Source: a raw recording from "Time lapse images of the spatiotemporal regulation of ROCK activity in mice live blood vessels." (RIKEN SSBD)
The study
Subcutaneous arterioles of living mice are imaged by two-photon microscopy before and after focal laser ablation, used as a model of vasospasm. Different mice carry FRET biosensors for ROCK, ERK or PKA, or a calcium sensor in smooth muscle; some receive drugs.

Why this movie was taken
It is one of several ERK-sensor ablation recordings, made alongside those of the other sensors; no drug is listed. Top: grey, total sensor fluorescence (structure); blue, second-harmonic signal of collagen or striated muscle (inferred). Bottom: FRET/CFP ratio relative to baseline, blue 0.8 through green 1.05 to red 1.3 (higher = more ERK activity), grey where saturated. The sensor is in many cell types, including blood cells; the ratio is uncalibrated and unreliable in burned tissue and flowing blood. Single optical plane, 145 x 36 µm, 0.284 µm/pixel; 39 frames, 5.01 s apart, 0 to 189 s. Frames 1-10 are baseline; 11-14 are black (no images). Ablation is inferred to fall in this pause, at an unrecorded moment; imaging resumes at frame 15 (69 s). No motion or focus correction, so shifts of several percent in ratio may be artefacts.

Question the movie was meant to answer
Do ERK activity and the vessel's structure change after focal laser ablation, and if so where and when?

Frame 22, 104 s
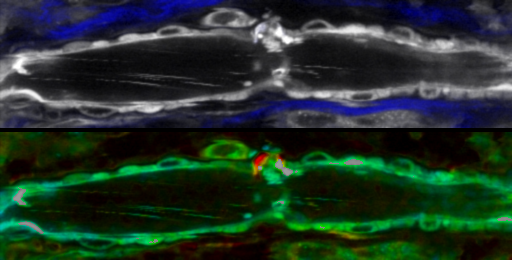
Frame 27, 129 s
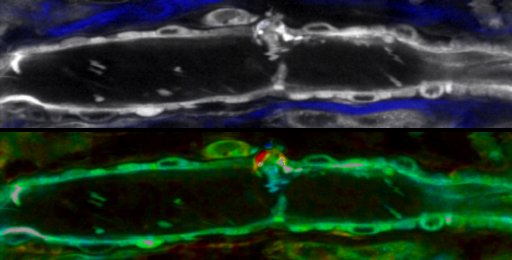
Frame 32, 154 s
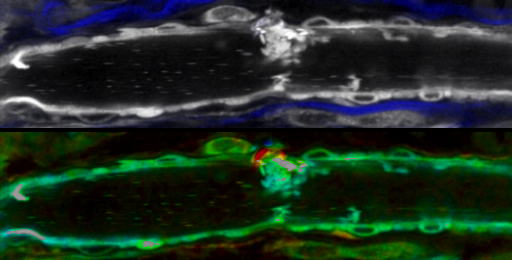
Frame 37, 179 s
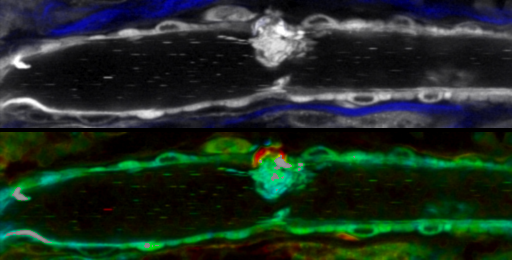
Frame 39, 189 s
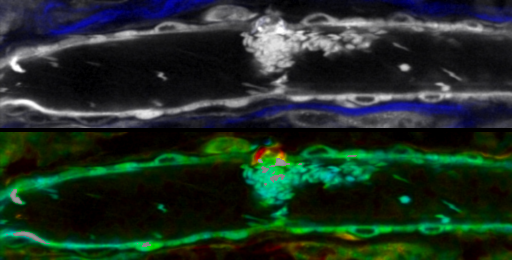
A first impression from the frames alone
The same lee-side strip is colonised twice: lost at first, then covered by a tail more than 20 µm long. Seen: small bodies line the wall just beyond the burn from about 109 to 144 s, forming a row at 139 s, and are mostly gone by 149 s. By 184 s a dense tail of individually resolved ovals covers this side within one 5 s interval and is still there at 189 s. Known: platelets collect in the decelerating zone downstream of a narrowing. Inference: the now-large mass and waist may have created a sheltered or decelerating pocket that turned transient adhesion into stable aggregation. An embolus of already packed cells sliding off the mass or arriving from elsewhere could also appear this fast, and flow direction is itself inferred.

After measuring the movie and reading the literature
Clot on injured arteriole suddenly trails a tail
In one of four recordings of a small artery burned in a living mouse, a 25-micrometre tail of packed small cells, probably platelets, appeared within five seconds beside the clot; it was joined to the clot, and how it got there could not be seen.

What cannot be shown comes first. There is no platelet label, no image between 179 and 184 s, no depth, no shear measurement and nothing after 189 s. How the tail arose, and whether it is stable, are therefore untested.

After the burn the arteriole closes and reopens from left to right, and a mass of small bright ovals grows from the burned wall. The reader proposed that the wall just beyond it was settled, cleared and settled again.

The first settling is not established. A few bodies lie under the wall in frames 23-30, and one holds its place across two frames. Most strip areas are within what wall glow gives at baseline. Frame matching is weak (0.23-0.36 around the 139 s row), but the visible tail itself scores only 0.48, so this neither proves nor refutes turnover. Moving cells sampled line by line may supply part of the row.

The tail is real: one event, two frames. Strip area goes from 35 to 95 um2, and the connected mass reaches 25 um beyond x=296 px against 5 um before. Fixed tissue matches across frames 37-39, which argues against a gross focus shift but not against a flexible tail entering the plane. Processing could not plausibly make it.

It is better described as joined to the clot than as a wall coating. A dimmer band separates it from the wall in 127 of 175 columns, though none is as dark as the lumen. Between the two frames 14 of 18 tail blocks shift alike, against 0 of 18 wall blocks, and the mass shifts left too. My earlier recoil reading is withdrawn for that reason.

The tail is probably downstream: slow streaks lean one way, if scanning is top to bottom, and reopening began on the left. The sheltered-pocket cause is possible but unmeasured. I tested delivery by fast flow instead. Dash-rich frames bracket the tail, and mass gains are larger in such intervals (9.2 against -0.1 um2, 15 intervals), but the correlation reaches p<0.05 in only 3 of 9 analysis choices. It is a lead.

None of three other movies shows a tail; only 200625_07 can test it, and it shows a far-side bulge that grew and was lost. The record says nothing about thrombus. Transient then stable aggregation beyond a narrowing is established (PMC6763557). What remains is one unlabelled example at near single-cell detail: modest interest.

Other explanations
1. Sheltered pocket makes transient adhesion stable (first reader), about 30% as a contributing cause. For: known mechanism; probably downstream; a large mass was there first. Against: no shear data; early adhesion barely shown; tail partly off the wall; persistence is 5 s.
2. Preformed aggregate arriving or sliding round the mass, about 35%. For: complete within 1 interval. Against: the mass did not shrink (83 -> 97 -> 109 um2), which argues against shedding but not against arrival from elsewhere. Later coherent motion does not show how it arrived.
3. Single cells adding during fast flow, about 35%. For: dash-rich frames 37 and 38 bracket it. Against: 1 event, fragile statistics.
4. Tail already present and swung into plane, about 20% (may overlap 2). Against: matched tissue and dark lumen in frame 37. A flexible tail in an unmoved plane is not excluded; no z-stack.
5. Early row partly moving cells sampled line by line, about 50%. For: dash rows in frames 28-29. Against: one body holds from frame 23 to 24.
6. Display, averaging or splicing. Smoothing, gamma and threshold change areas, and any undocumented frame averaging could blur moving cells into rows (early row at risk). They could not plausibly make 25 um of resolved ovals in 2 frames; no imaged consecutive frames are identical. A single plane can create or hide an apparent arrival.

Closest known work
Nearest opened: PMC6763557 (passages), a review of Nesbitt et al. (transient discoid aggregates translocate into a downstream deceleration zone and stabilise) and Westein et al. (post-stenosis aggregation via VWF). Same: transient then more stable aggregation beyond a narrowing. Differs: here no label and no shear, and the tail is joined to the mass. Left as new: one sudden tail at near single-cell detail, not a new mechanism.
PMC3788741 (passages): simulation with mouse laser-injured arterioles; stagnation zones up- and downstream of a thrombus; no sudden tail in passages read.
PMC10771506 (passages): laser-injury clot; growth and stretching slower, embolization rapid; no sudden tail in passages read.
PMC3806794 (abstract only): wall streams supply platelets at a stenosis.

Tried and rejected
Recoil of the tail into the mass: withdrawn, because the mass also moves left (median -5,-1 px) and the lower wall moves +2 px in x, so it was not stationary as first stated. Clean gap between tail and wall: rejected, 0 of 175 columns reach lumen level. Fast-flow growth as a significant effect: rejected as fragile. Frame-to-frame correlation as proof that the early bodies turned over: rejected, since the visible tail scores only 0.48. Threshold area for the early row: too contaminated by wall glow. Gross plane shift: fixed tissue matches in frames 37-39. First alignment script failed and was rerun.

